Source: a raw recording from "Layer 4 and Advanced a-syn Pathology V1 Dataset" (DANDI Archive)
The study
Alpha-synuclein preformed fibrils, which seed Lewy-like aggregates, were injected into mouse primary visual cortex (V1), and neuronal calcium was imaged there in vivo, in layer 4 at 3-6 months and, in Thy1-jRGECO1a mice, at 11-13 months. The collection was made to follow activity at these stages.

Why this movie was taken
It is one of many runs, not chosen for what it shows, so it may be uneventful. A live Thy1-jRGECO1a mouse was imaged by two-photon in V1, 11 months after injection; the file does not say whether it got fibrils or was a control. The run is labelled DG, read as drifting gratings; stimulus times are not stored. jRGECO1a, a red calcium indicator in excitatory neurons, brightens when they fire and does not label aggregates. Left: fluorescence. Right: rise above each pixel's 30th percentile in the clip, black 0% to white +70%; fine speckle is noise, embossed edges are tissue motion. The clip is 59.6 s, 150 frames, each averaging 4 raw frames (10 Hz), from raw frames 844-1443 of 1500. Frames were rigidly aligned and smoothed, so brief events are blurred. Scale not recorded; orientation uncertain.

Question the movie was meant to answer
Which spots in the field, if any, change in brightness during the run, when, and do any change together?

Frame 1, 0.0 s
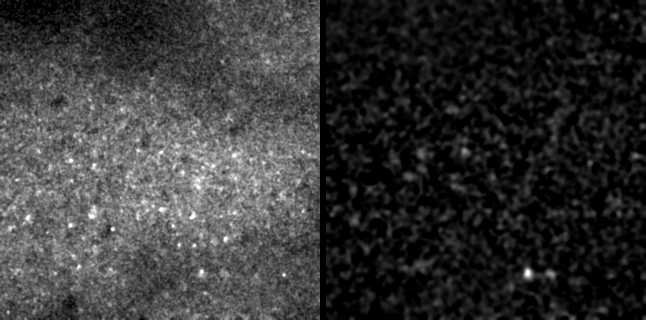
This is the visual cortex of a living mouse, where excitatory neurons carry jRGECO1a. Spikes open voltage-gated calcium channels, calcium binds the indicator, and fluorescence climbs quickly, then decays over roughly a second or less after a brief burst. V1 neurons typically prefer particular grating orientations, so a drifting grating should recruit a sparse subset, and cells with shared tuning or input may rise together. Seeded alpha-synuclein could disturb that pattern through synaptic loss or altered excitability, but this mouse's treatment is unknown and aggregates are not labelled.

Most of the glow is probably neuropil, the mesh of dendrites and axons, with few clearly outlined cell bodies. The broad dim region along one edge is probably shadowed by a surface vessel, and small dark gaps may be unlabelled cell bodies or vessels in cross-section. Sharp bright puncta could be processes cut across, small somata, or indicator and lipofuscin stored in lysosomes; only the first two should flicker with firing.

The network is mostly quiet now. One compact spot is well above its baseline, with a weaker neighbour beside it, so a calcium event is probably already under way there. The patches in the close-up barely exceed noise, and one frame cannot establish coactivity.

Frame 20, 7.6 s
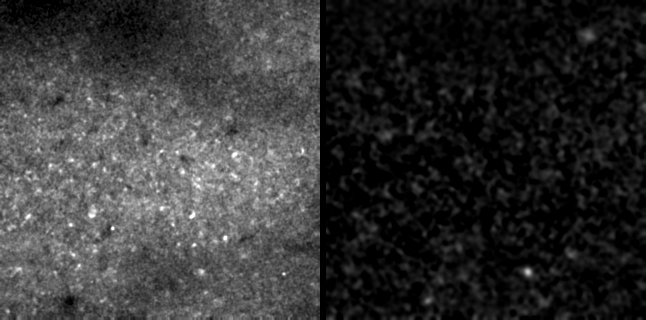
Small groups of excitatory neurons or their processes take brief turns being active, while the tissue as a whole brightens twice, around 0.4 and 4.4 s. A source at the shadow margin rises with both lifts and is quiet between them, so local firing probably accompanies a shared neuropil signal. Two episodes cannot yet establish a rhythm.

The spot that was bright at the start falls to near baseline by 1.2 s, while its weaker neighbour stays up and is strongest around 2.0 s. They are therefore probably separate sources. Several scattered spots also rise with the first lift and mostly decay within about a second, as expected for calcium being cleared and unbinding from jRGECO1a.

The strongest rise, at 2.0-2.8 s, is a spot at the tissue edge, alongside an irregular patch that could be dendrite or neuropil, or partly tissue motion. Both largely fade by 4.0-4.4 s. The original spot then reactivates, faintly at 6.4 s and clearly at 7.6 s, which argues for a genuinely active cell or process.

Many of the brightest puncta barely change, consistent with stored indicator or lipofuscin, or simply silent structures.

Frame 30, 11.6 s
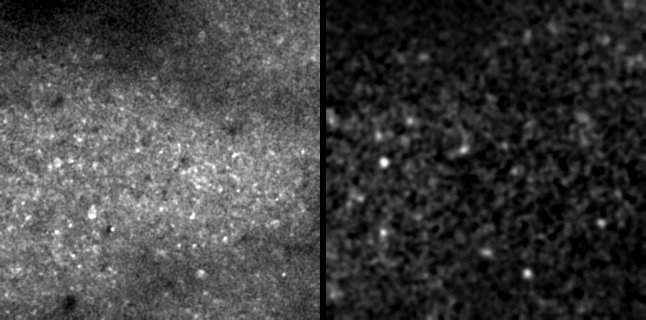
Different small sets of excitatory cells or processes take turns firing over a third diffuse lift, while one source stays active throughout. The lift peaks at 8.4 s, again about 4 s after the last, and the shadow-margin source rises with it, more strongly than before. Three evenly spaced lifts joined by the same source would fit a repeating visual stimulus such as the gratings, though stimulus times are unknown.

The repeatedly active spot is strong at 8.0-9.2 s, and its weaker neighbour is brightest with it at 8.4-8.8 s. It sags by 9.6 s and recovers at 10.4-10.8 s, remaining up at 11.6 s after the neighbour has gone dark. Repeated bursts, refilling calcium before it is fully cleared, would explain this better than one slow decay.

A source elsewhere then peaks around 10.0-10.4 s. By 11.6 s a new cluster is active, two of its members having begun by 10.8 s. One has a curved tail that could be a dendrite or cell rim, or partly motion. The background is climbing again by then, so the weakest members of the cluster may be partly neuropil.

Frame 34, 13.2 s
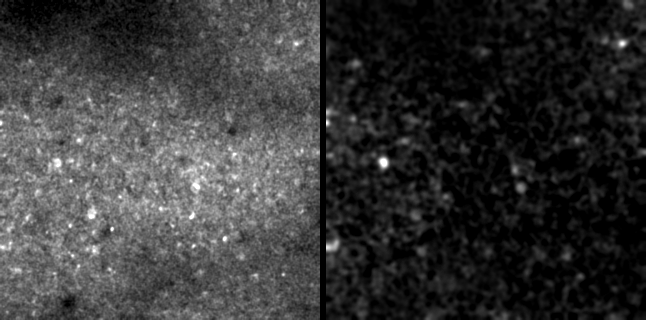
The excitatory population reaches its largest diffuse lift so far, at 12.4 s, while activity passes to another small set. The lift again comes about 4 s after the previous one and is ebbing by 13.2 s. The tissue's fine structure stays the same through it, so neuropil activity is a better explanation than a focus change.

One strong source fires again across it. Bright at 11.6 s, it sags by 12.4 s, then climbs to a stronger peak at 13.2 s as the background falls, so calcium probably entered again before the earlier load had been cleared. The other members of the 11.6 s group decay at different rates: the curved-tailed source fades by about 12.4-12.8 s, while another declines gradually to 12.8 s.

A central source rises at 12.0 s and peaks at 12.4-12.8 s. By 12.4 s, one distant source and another lower in the tissue have joined it. A rounded neighbour, probably a soma, follows at 12.8 s and outlasts the central source. These staggered overlaps suggest loosely shared drive rather than one synchronous event. The new signals cut by the tissue edge at 13.2 s may be partly motion.

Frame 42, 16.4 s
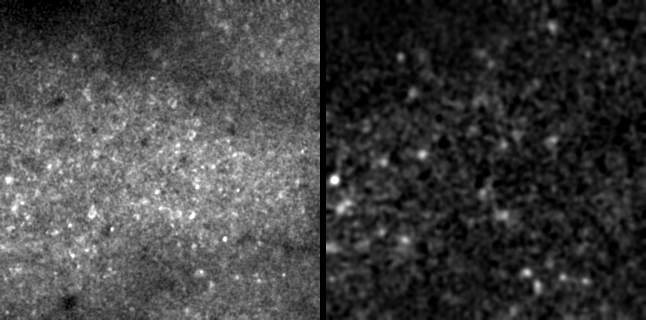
The excitatory network passes activity from one source to the next, then brightens at many sites at once as another diffuse lift begins. The strong source from 13.2 s falls to about half by 14.0-14.4 s and is low by 15.2 s, as expected if firing dwindles and calcium is cleared; it rises again with the lift at 16.4 s. By 14.4 s an elongated structure, perhaps a tilted soma or thick dendrite, is strongly active. It holds to 14.8 s and fades by 16.0 s, while a weaker source in distant tissue outlasts it. A compact source at the tissue edge starts at 14.8 s, is strong by 15.2 s and stays high, suggesting continued firing.

At 16.4 s scattered spots rise together, including a group lower in the tissue led by the source that was active at 6-12 s. This is the broadest overlap so far, and it begins about 4 s after the 12.4 s lift. Such spacing points to a repeating visual drive, although stimulus times are not stored. In mouse V1, neuropil responds to gratings more reliably than neighbouring cells do (PMC5519560), so a diffuse rise with a changing set of spots is what such drive could produce.

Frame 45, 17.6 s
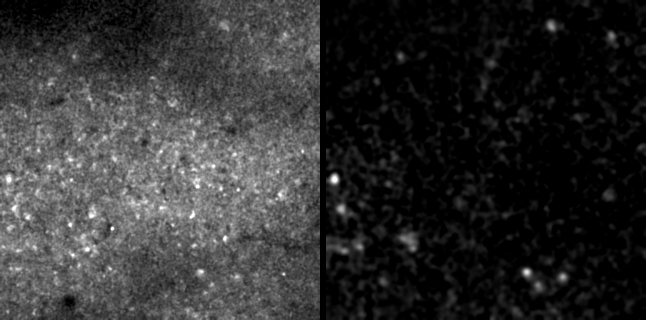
The broad activation peaks at 16.8 s and then resolves into separate calcium events rather than one event shared equally by all the neurons. The tissue-edge source stays strong throughout, so it has probably kept firing since about 15 s, while its close neighbour peaks at 16.8-17.2 s and then weakens. In the lower group, the leading source, the soma-like one active earlier, climbs to its peak at 16.8-17.2 s and begins to ease by 17.6 s. One companion is already gone by 17.2 s, whereas another remains visible to the end. The shadow-margin source also rises again at 16.8-17.2 s, as it did in earlier lifts. Two central sources are largely lost by 17.2 s, as two distant ones become clear; one of these is fading again by 17.6 s.

These different time courses support local firing within a shared rise. The diffuse background falls across nearly the whole field by 17.6 s without any change in the tissue's fine structure, so neuropil drive ending is the better explanation. Its timing, about 4 s after the last lift, again suggests that the drive repeats, perhaps with the gratings.

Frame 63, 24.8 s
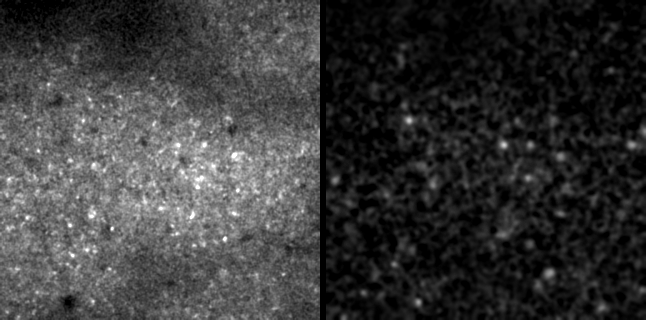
The excitatory network falls almost silent, then small sets take turns between two further diffuse lifts, a slight one at 20.4 s and a stronger one at 24.4-24.8 s. Both keep the roughly 4 s spacing of earlier lifts. The shadow-margin source fires clearly with the first, at 20.4-20.8 s, although the field barely brightens, so its rise is not just added background. With the second it is weak.

The lower group and distant sources have largely decayed by 18.8 s. The tissue-edge source dips at 18.0-18.4 s, returns to full strength by 19.2 s and falls only after 20.4 s. Renewed spiking probably sustained it for about 6 s, since jRGECO1a decay after one burst would be much shorter.

At 20.8 s two lower-group members faintly reappear together, while a source beside the shadowed tissue rises at 21.2 s and lingers to 22.4 s. A compact source peaks at 22.0-22.4 s, and a far-edge source peaks at 22.8-23.2 s, is declining by 23.6 s and is dark by 24.8 s.

At 24.8 s many central spots rise modestly with the lift, along with a rounded lower source: the neighbour of the soma active earlier.

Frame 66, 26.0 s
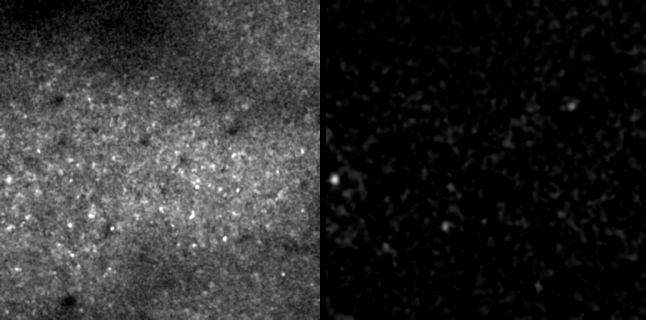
The weak, widespread activation ends within about a second, while one source keeps firing against the trend. The tissue-edge source, only faint at 24.8 s, is strong by 25.2 s and stays high to 26.0 s as the rest of the field dims. A global brightness change could not produce that, so sustained local spiking is likely.

The central sources fade at different rates: one of the central pair weakens first and its partner lingers to 25.6 s, while a nearby source peaks only at 25.2 s. The rounded lower source is nearly gone by 25.2 s, but its small neighbour outlasts it. This fits separate calcium events riding on a shared lift. The diffuse background falls too while the tissue's fine structure stays the same, so the shared part is probably neuropil activity ebbing rather than a shift in focus. A lift this short, recurring about every 4 s, would suit a brief response to each stimulus.

A compact source then appears at 25.6 s and strengthens by 26.0 s, when another becomes clear near the shadowed tissue, returning the population to sparse, staggered activity.

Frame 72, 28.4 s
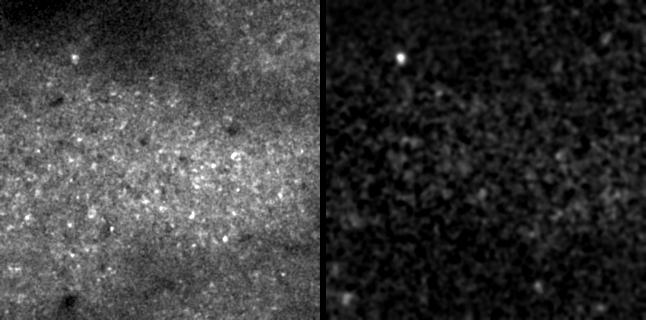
The excitatory network stays in its sparse mode, with sources taking overlapping turns of about 1-2 s, before another diffuse lift begins. The tissue-edge source falls to about half by 26.4 s and near baseline by 26.8 s, so its sustained firing has probably stopped and calcium is clearing. Patches beside it form a broken ring at 26.4 s, perhaps a cell rim or neighbouring processes; one side lingers to 27.2 s.

As the two sources from 26.0 s fade, a rounded source, probably a soma, appears at 26.8 s and holds to 28.0 s, suggesting repeated spikes. A distant source peaks at 27.2 s. Another, bordering the shadowed tissue, is strong at 27.6-28.0 s and nearly gone by 28.4 s, just as the shadow-margin source, first clear at 28.0 s, reaches its strongest level so far.

That opposite timing marks these two as independent. The shadow-margin source has also risen with the lifts near 0.4, 4.4, 8.4, 16.8 and 20.4 s, and the background climbs with it again now. A cell driven by a visual stimulus repeating about every 4 s would behave this way, responding to some presentations and not others. The lift may inflate the weak lower sources appearing at 28.4 s.

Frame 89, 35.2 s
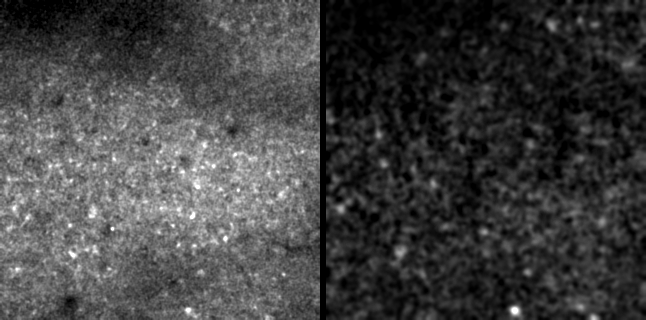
The excitatory network produces a brief, widespread burst of calcium events, then narrows to one central source that keeps building. By 29.6 s about ten scattered sources are up together while the shadow-margin source decays. They are compact spots above a lift that is no longer growing, so they are good evidence for near-synchronous firing. Shared visual or arousal-related drive is a plausible cause.

Nearly all have faded by 30.8 s. One central source lingers, and a close neighbour, not evident at 29.6 s, joins it. The first is gone by 31.6 s, but the neighbour persists and climbs to a very strong peak at 33.2-34.0 s, probably because repeated spikes added calcium faster than it was cleared. Another central source overlaps at 32.8-33.6 s but is already weakening at 34.0 s, so the two are not locked together.

By 35.2 s the dominant source is near baseline and a different one fires strongly at the field's edge. Diffuse lifts come at 32.4 s, weakly and 4 s after the last, and at 35.2 s, earlier than that spacing predicts. Shared drive is therefore not purely rhythmic; spontaneous or arousal-related activity may add to it. The weak scattered spots at 35.2 s are probably partly neuropil.

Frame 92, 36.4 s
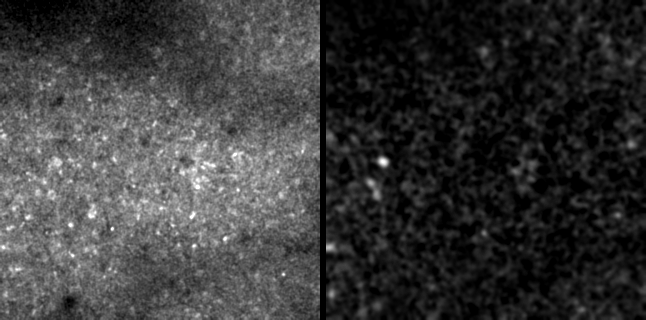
The excitatory network hands activity from the field-edge source to a small local group while the diffuse lift ends. The edge source is already weaker at 35.6 s and gone by 36.0 s, consistent with calcium clearing after firing stops. Over the same interval the source that fired strongly at 11.6-13.6 s becomes active again, climbing from faint at 35.2 s to strong at 36.0 s and holding at 36.4 s. It looks rounded in the fluorescence, so it is probably a soma that keeps spiking.

A short, two-lobed structure beside it becomes clear at 36.0 s and also persists. It could be a neighbouring cell's rim or a dendrite. Its later onset suggests loosely shared local drive, but does not show a connection.

These rises oppose the falling background, so a global brightness change cannot explain them. Most of the weak scattered spots from 35.2 s fade with that background, so they were probably neuropil rather than separate firing. A faint central cluster at 36.4 s remains uncertain because it barely exceeds the background.

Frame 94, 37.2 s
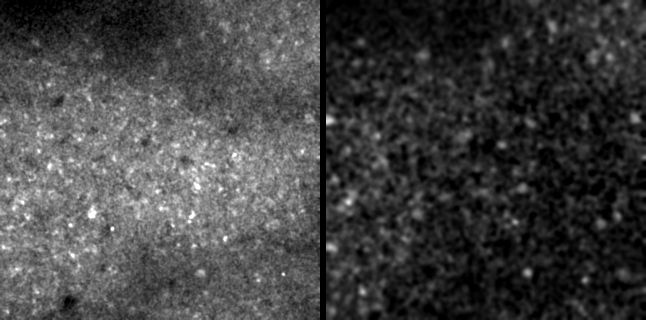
The small local group winds down, and a patchy lift spreads across the tissue in its place. The probable soma has already dimmed by 36.8 s and is at less than half its peak by 37.2 s, and its two-lobed neighbour has faded even further. The tissue's fine structure does not change while they fall, so this is probably real calcium clearance as spiking slackens. Their different decay rates again suggest separate calcium signals. A compact source at the tissue edge strengthens at 36.8 s against this decay, then weakens, while a central source is up only briefly.

By 37.2 s many faint spots appear together, including a small cluster near the old group, an edge source and a rounded lower source. The last lies where the soma active at 0-12 and 16-18 s was, so that cell is probably firing again. Because the imaged structure is stable, the background rise is more likely shared neuropil drive than a change of plane. Most of the spots are still weak, however, so the lift alone does not show which cells fire together.

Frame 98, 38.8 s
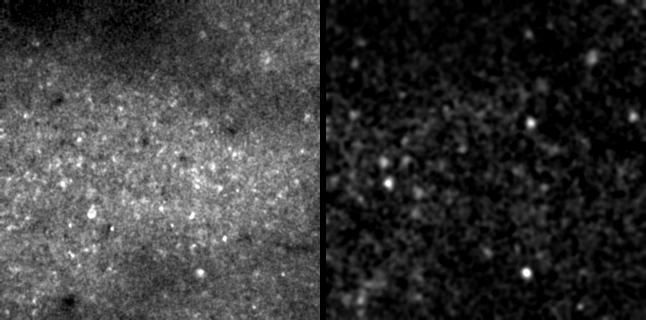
The patchy lift peaks at 37.6 s and resolves into distinct calcium events, with more than ten sources clearly active at once. The rounded lower soma climbs from faint at 37.2 s to strong by 37.6 s and stays strong to 38.8 s, standing out in the fluorescence as the background falls. Repeated spiking probably sustains it. A compact source near the shadowed tissue builds alongside it, more gradually, and is strong at 38.8 s.

Elsewhere, a small local group fires in staggered order. The tissue-edge source that was active at 15-20 s is strong again at 37.6-38.0 s and low by 38.8 s. The probable soma from 36.0 s refires, peaking at 38.4 s, and its close neighbour, only weakly up at 38.0 s, is brightest at 38.8 s as it fades. Two weaker companions rise together at 38.0 s and decline by 38.8 s. Shared input with different spike timing would fit; the sequence does not show that one cell drives the next.

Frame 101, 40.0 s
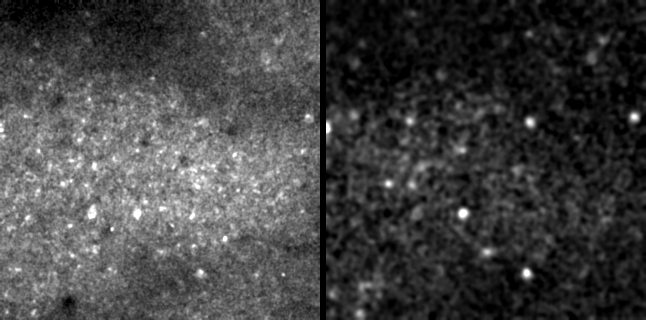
The excitatory network reaches its broadest joint activity so far, with about 18 sources clearly up by 40.0 s, and recruits a new, strongly active cell. A central source, probably a soma because it stands out as a compact rounded body in the fluorescence, is barely up at 39.2 s, clear at 39.6 s and very strong by 40.0 s. This stepwise climb suggests successive spikes adding calcium faster than the cell clears it. A smaller source below it builds more gradually over the same interval, so the two overlap but need not share spikes.

The rounded lower soma and the source near the shadowed tissue stay high, with the soma easing slightly by 40.0 s. Two sources at opposite field edges strengthen by 39.6 s and remain up, though the one cut by the frame border could be partly motion. Meanwhile, the local group winds down: one member is weak by 39.2 s, while its neighbour stays high. The background lifts at 40.0 s, so the faintest newcomers may be partly neuropil, but the strong sources rise far above it. Shared visual or arousal-related drive could recruit so many at once.

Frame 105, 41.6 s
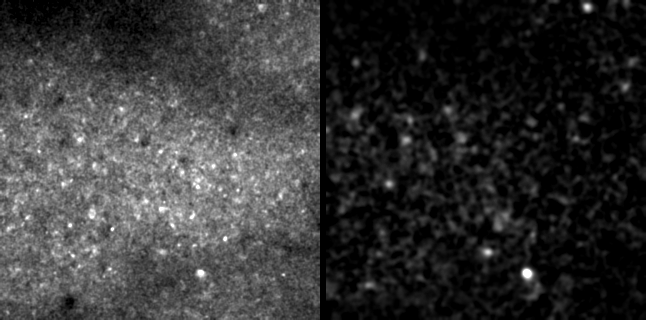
The excitatory network passes the peak of a diffuse lift at 40.4 s and winds down most of its active set, while the rounded lower soma fires again. That soma dips at 40.4 s, then climbs through 41.2 s to its strongest level at 41.6 s as the background falls, so fresh spikes have probably reloaded its calcium before the earlier load cleared. The central soma stays high through 40.8 s, falls at 41.2 s and is near baseline by 41.6 s, as expected when firing stops. The smaller source below it persists, so the two were not locked together. The source near the shadowed tissue and both edge sources fade on separate schedules.

Brief newcomers include an irregular central patch and a compact lower-edge source, both clear at 40.4-40.8 s and mostly faded afterward. A distant source appears at 40.8 s and stays up, opposing the background. The central patch rides on the lift, so it may be partly neuropil. The tissue's fine structure stays constant, so the separate decays reflect real calcium clearance rather than a focus change.

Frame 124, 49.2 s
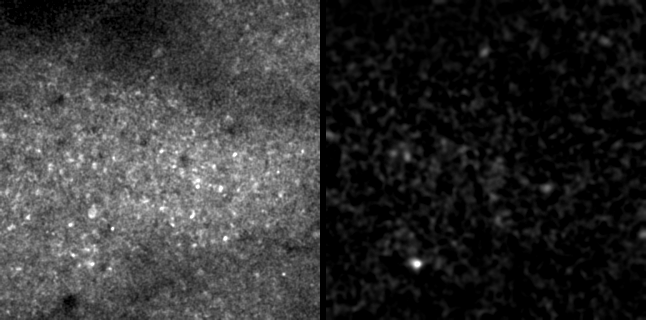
The excitatory network fires in bouts and then becomes sparse. The rounded lower soma is strong through 44.0 s, drops to a low level at 44.8-45.2 s, recovers from 45.6 s to a second strong bout at 46.0-47.2 s and is near baseline by 49.2 s, so fresh spikes probably reloaded its calcium.

The central soma that fired at 40.0 s flares again at 43.6-44.4 s, and the smaller source below it recovers with it, as they did before. The flare is over by 45.6 s while its companion lingers, so they tend to fire together without matching time courses. At 44.4-44.8 s about a dozen sources are active at once as a diffuse lift builds. Among them, a field-edge source stays strong until 45.6 s.

At 46.8 s the neighbour from the earlier local group flares with the lower soma against a dark background, and the tissue-edge source is up too. The soma and that neighbour were also active together at 38.4-41.6 s, a hint of recurring coactivity. After near-silence at 48.0 s and a weak lift at 48.4 s, a lower source, then faint, is strong by 49.2 s. These rises are local, so global brightness cannot explain them.

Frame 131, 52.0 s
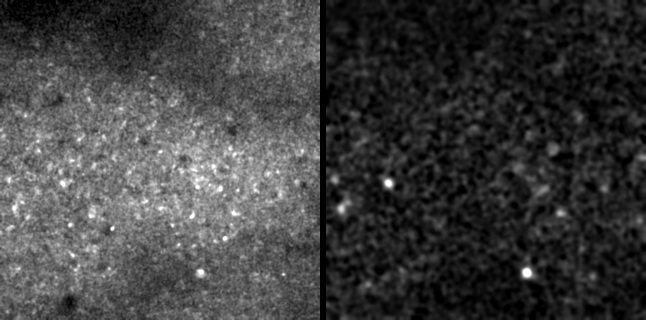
The excitatory network hands activity from two staggered sources to a pair that rises almost in step. The lower source from 49.2 s holds to 49.6 s, weakens at 50.0 s and is nearly lost by 50.4 s, a decay consistent with calcium clearing after spiking ends. Meanwhile a central source climbs from faint to a plateau at 50.0-50.8 s and persists to 51.2 s, so it probably received several spikes.

At 51.2 s two neighbours at the tissue edge and several distant sources are up together against a dark background, which suggests brief shared drive. The edge neighbours are the pair that were active together around 15-20 s. The distant group mostly fades by 51.6 s, while the edge neighbours decline only by 52.0 s.

Two widely separated sources, both faint at 51.2 s, are clear by 51.6 s and strongest at 52.0 s. They are the rounded lower soma and the source that flared with it at 46.8 s, and they also overlapped at 38.4-41.6 s. A third joint episode is good evidence that they tend to be active together, perhaps from common input. A diffuse lift at 52.0 s may add slightly to the final step.

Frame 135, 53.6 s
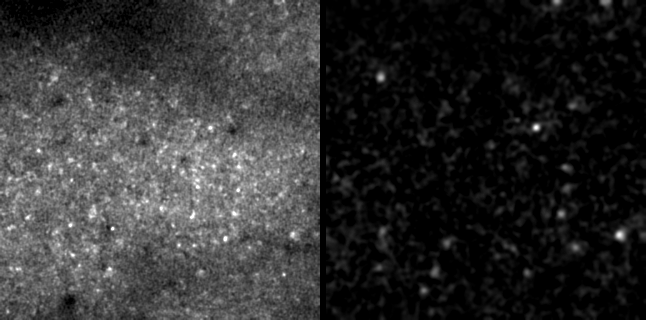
The excitatory network relays activity through several sources as a strong diffuse lift peaks at 52.4 s, and the parallel pair from 52.0 s comes apart. One member eases at 52.4 s, is at half by 52.8 s and low by 53.2 s, while its partner, the rounded lower soma, stays strong to 52.8 s and fades to a weak remnant by 53.6 s. A shared trigger followed by extra spikes in the soma would fit.

A source already moderate at 52.0 s is strong at 52.4-52.8 s, then decays. A lower source follows, strong at 52.8-53.2 s and faint by 53.6 s. A field-edge source becomes clear at 52.8 s and strong at 53.2-53.6 s. This order resembles sequential recruitment but does not show that one cell drives the next.

The lift comes 4 s after the one at 48.4 s, in step with the spacing seen earlier in the run, and it ebbs by 53.2-53.6 s. By then a central source and one beside the shadowed tissue brighten together against the falling background. Local calcium entry is therefore likely, though one overlap cannot establish a shared input.

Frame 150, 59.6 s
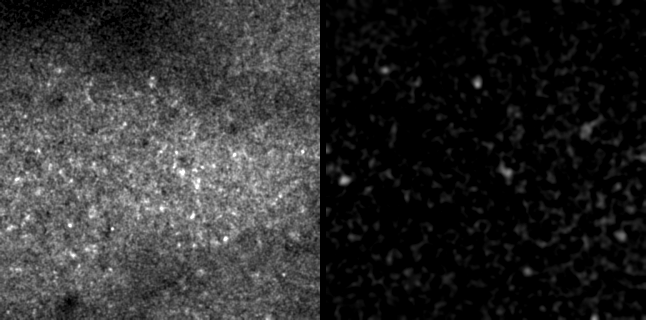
The excitatory network makes a last cluster of strong events, then winds down to a few weak sources. By 54.4 s the trio from 53.6 s has faded or changed, and several scattered sources are up together against a dark background, so brief shared drive is plausible. The strongest, a compact lower body and probably a soma, is past its peak but still clearly raised at 55.6-56.0 s and gone by about 57 s; another lower soma flares at 55.2-56.0 s beside it. A lower source, faint at 53.6 s, instead builds through 55.6 s, so this group did not share one time course.

After 55.6 s a source at the field edge takes over, strong from 56.4 to 58.4 s and largely gone by 59.6 s, though the frame border makes motion a possible contributor. Another fires beside the shadowed tissue at 56.0-56.8 s. The expected lift near 56.4 s is barely visible, and at 59.6 s only weak signals remain.

Across the run, sparse and staggered firing rode on diffuse lifts spaced about 4 s apart, with a few pairs active together more than once. The spacing suggests a repeating visual drive, but without stimulus times or treatment, neither tuning nor a synuclein effect can be inferred.

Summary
In this V1 field, spiking lets calcium into excitatory neurons, jRGECO1a brightens, and the signal fades as calcium is cleared. Two patterns overlap. Compact sources fire sparsely and in turn, most for 1-2 s. Beneath them, the whole tissue lifts briefly by an average of about 4-5%, close to every 4 s: near 0.4, 4.4, 8.4, 12.4, 16.8, 20.4, 24.8, 28.4, 32.4, 40.4, 48.4 and 52.4 s, with extra or displaced lifts at 35.2, 37.6, 45 and 50.4 s. The lifts scale with local fluorescence and fine structure stays constant, so they are probably neuropil activity rather than stray light or focus shifts. One lower source, probably a soma, fires in bouts at 0, 6-12, 16-18, 37-44, 46-48 and 52-53 s. A tissue-edge source is active at 15-21 s and again around 25, 38, 46 and 51 s. The broadest overlaps of compact sources come at 16.8 s and 37.6-41.2 s. By 59.6 s only weak signals remain. Neither tuning nor a synuclein effect can be inferred.

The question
Yes. Many compact spots clearly change: the lower soma, the tissue-edge source, a central source (peak 33.2-34.0 s), a central soma (40.0 and 44.0 s) and others. Several brighten while the background falls, so a global brightness change cannot explain them. Some change together. Up to about 18 sources are clearly active at once near 40.0 s, 15 at 16.8 s and about ten at 29.6 s. A shadow-margin source rises with the lifts near 0.4, 4.4, 8.4, 16.8, 20.4 and 28.4 s, but not with all of them. The lower soma and one distant source are active together at 38-42, 46-47 and 52 s, though the soma also fires alone, and two tissue-edge neighbours share bouts near 17 and 51 s. These are repeated pairings, not proof of a stable ensemble. The likeliest common cause of the lifts is the repeating visual stimulus, but its times are not stored; frame averaging limits exact synchrony.

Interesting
1. The lifts keep a 4.0 s spacing. Three other runs of this dataset, including two other mice, show the same period, and in all four it peaks at a similar phase, within about 0.6 s, counted from the start of the run. That favours grating presentations over a spontaneous rhythm, and in mouse V1 neuropil follows gratings more reliably than cells do (PMC5519560). Confidence is fairly high for the rhythm, moderate for its cause. Test: align to logged stimulus times and compare with grey-screen runs.

2. The lower soma and one distant source rise together three times in the last third of the run. Their traces correlate at 0.69, well above time-shifted versions of the same pair, but the pair was picked from many, so confidence is moderate. Common input or shared tuning could explain it. Test: look for the pair in other runs, after removing neuropil and stimulus-locked components.

3. Most of the brightest puncta persist at the same positions from 0 to 59.6 s without large rises. They may be indicator stored in lysosomes, which is known in Thy1-jRGECO1a lines (PMC6181368), or lipofuscin, rather than silent processes. Confidence is moderate. Test: check their emission spectrum, image unlabelled littermates, and stain for lysosomes and phosphorylated synuclein.

